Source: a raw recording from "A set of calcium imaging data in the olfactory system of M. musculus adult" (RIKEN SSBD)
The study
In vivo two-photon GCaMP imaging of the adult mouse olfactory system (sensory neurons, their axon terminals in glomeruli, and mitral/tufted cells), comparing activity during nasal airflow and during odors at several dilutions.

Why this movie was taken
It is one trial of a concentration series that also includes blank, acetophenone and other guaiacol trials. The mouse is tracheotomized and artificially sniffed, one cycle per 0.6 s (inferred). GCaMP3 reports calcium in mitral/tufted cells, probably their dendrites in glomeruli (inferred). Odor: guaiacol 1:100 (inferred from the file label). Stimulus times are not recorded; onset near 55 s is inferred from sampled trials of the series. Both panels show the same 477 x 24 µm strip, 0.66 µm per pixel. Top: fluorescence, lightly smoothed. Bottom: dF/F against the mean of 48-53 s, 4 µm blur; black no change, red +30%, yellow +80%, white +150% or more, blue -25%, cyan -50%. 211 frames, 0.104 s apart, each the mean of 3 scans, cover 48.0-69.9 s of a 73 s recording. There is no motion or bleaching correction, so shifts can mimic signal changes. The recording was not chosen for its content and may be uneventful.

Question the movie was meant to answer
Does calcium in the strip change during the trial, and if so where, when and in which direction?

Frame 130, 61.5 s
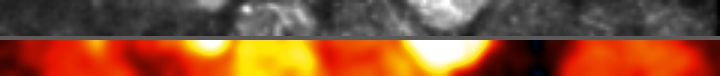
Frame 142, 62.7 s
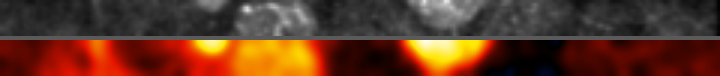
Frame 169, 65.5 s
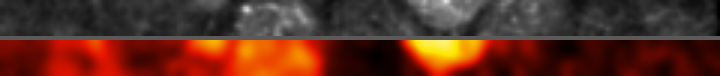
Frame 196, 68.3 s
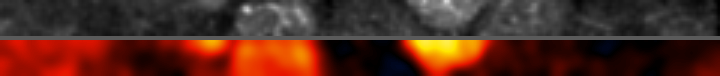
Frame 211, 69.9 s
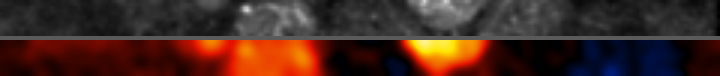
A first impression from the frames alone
A sniff-refilled after-response persists for about 8 s, in opposite phase to the opposite-end patches. After the general decline from about 61.5 s, the wedge still swings between about 50% and 100% and rebounds after each dip near the 0.6 s period. Calcium is therefore being re-supplied rather than only draining away. Its peaks fall about half a cycle from those of the opposite-end patches. Notes say the same wedge returns to baseline after acetophenone, so the persistence is odor-dependent. Guaiacol held in mucus and re-sampled by airflow is the simplest inference; desorption during the no-flow or outward phase could account for the opposite timing.

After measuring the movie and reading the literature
A glomerulus flips sniff timing after odor ends
In two of two recordings with the smell guaiacol, from one mouse, one odor-processing spot stayed active for at least 8 seconds after the smell apparently ended and pulsed at about the sniff rate, but roughly half a sniff out of step with its own earlier timing; the cause is untested.

No airflow, odor or inhibition trace exists, so the cause of what follows is untested, and odor offset is inferred from the signals.

The wedge-shaped glomerulus does stay active after guaiacol. Its calcium falls quickly near 61.5 s, then rests on a shelf, 48% of plateau at 63 s and 38% when the movie ends. This occurs in 2 of 2 guaiacol trials and 0 of 3 controls. Acetophenone drives the same wedge almost as hard, yet it drops to 5-8% by 63 s. Indicator and glomerulus can recover fast; persistence belongs to the guaiacol trials.

The shelf pulses at about the sniff rate, with 24% and 15% amplitude against 1-2% in controls. The lock is clean in the main movie and looser in the weaker dose, where the best frequency is 1.632 against 1.668 Hz in the right patches. Image shift is no larger than at baseline, and clipping is negligible. Averaging of three scans still leaves nearly six samples per cycle, and unchanged-phase synthetic traces return a shift near zero.

The timing needs restating. The late wedge is a half cycle from the right patches (192° and 210°) but about a quarter cycle from the left. The right patches simply return to their pre-odor airflow rhythm. The wedge changes: its phase differs by 159-179° between odor and after-odor epochs, in all three sub-regions and both trials. The left patch, middle glomerulus and another small spot persist without flipping in both trials. A second small spot may flip in one trial and is too weak to read in the other, so I do not claim that only the wedge flips.

Residual guaiacol, in mucus or tubing, is a sensible cause of persistence. Nose-wide desorption in the opposite flow phase is weakened because most persistent places do not flip. A weak drive carved by airflow-timed suppression is my leading guess at only 30%. Amplitude collapses and regrows through the transition, and acetophenone can silence the right patches. But wedge swings do not grow with right-patch swings (r -0.69 and 0.08), which speaks against its simplest form. Latency lengthening also struggles: at similar drive, phase is 5° at onset and 57° at offset, and published shifts are about 60 ms.

One mouse, one field, only the wedge's edge in view. The record reports none of this. Iwata 2017, the probable source, and the odor-afterimage paper could not be read. Persistence and graded timing shifts are known kinds of effect; the nearest opened paper, PMC7378796, shows no half-cycle change after odor.

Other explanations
1. Longer latency at weaker drive, about 25%. For: the phase moves in the delaying direction, and published mitral firing is later at weaker drive. Against: at matched drive in Gua100, phase is 5° during onset (drive 2.27) but 57° during offset (2.33), though onset is a rising transient; Gua300 and Acp2700 keep normal phase at plateaus of 2.96 and 2.87; published shift is about 60 ms, here about 300 ms.
2. Guaiacol desorbing in the no-flow or outward phase (first reader), about 20%. For: predicts opposite timing, and small95 may flip too in one trial. Against: left, middle and spot31 persist without flipping in 2 of 2 trials, so a nose-wide reversal is unlikely; a zone-specific one is not excluded.
3. Self-sustained bulb activity with little odor left, about 10%. For: long shelf. Against: equal excitation by acetophenone leaves none.
4. Odor left in the delivery line: not separable from mucus; explains persistence, not a selective flip.
5. Motion, pulsation, laser ripple, averaging or clipping, about 3%. Against: checks above; 3-frame averaging leaves 5.8 samples per cycle and strongly attenuates faster rhythms that could alias. No inert channel.
The rest is unassigned.

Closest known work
Nearest opened: PMC7378796. Same: sniff-locked timing shifts with excitation (putative mitral cells 207 ms with odor, 269 ms before); inhalation-linked hyperpolarization of tufted cells. Differs: about 60 ms, odor against baseline; no half-cycle change in a response that outlasts odor. Left as new: that change, in one glomerulus, 2 of 2 trials.
PMC3761593 (Patterson 2013, 'persist as an odor afterimage'): could not be opened; the title suggests persistence is known, phase unchecked.
PMC4672005 (opened passages): timing changes with concentration and adaptation; no post-odor phase in passages read.
PMC3578271 (opened passages): transient OFF responses in juxtaglomerular cells, not a pulsing shelf.
PMC3626767 (opened passages): slower recovery of retronasal responses; steady flow, slow reporter, no phase.
PMC3027679 (opened passages): airflow reshapes bulb responses; no after-response found.
PMC3610170 (opened, searched words absent).
PMC5179112 (abstract only): excitation then inhibition across respiration.

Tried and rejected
- Slow indicator decay: rejected by acetophenone trials.
- Motion or ripple: rejected by registration and phase map. small95 pulses weakly, but its own possible flip makes it an imperfect control.
- Detrending artefact: rejected by synthetic traces.
- Clipping: 16-17% of wedge pixel-frames clip during odor, so in-odor amplitude may be underestimated; late 0-0.03%.
- Common clock shift: rejected; left and middle keep phase, and right returns to baseline phase.
- Wedge-only flip: withdrawn (small95).
- Suppression scaling with airflow patches: tested, not supported.
- Raw F0 across movies: unusable, the blank has a different brightness scale.

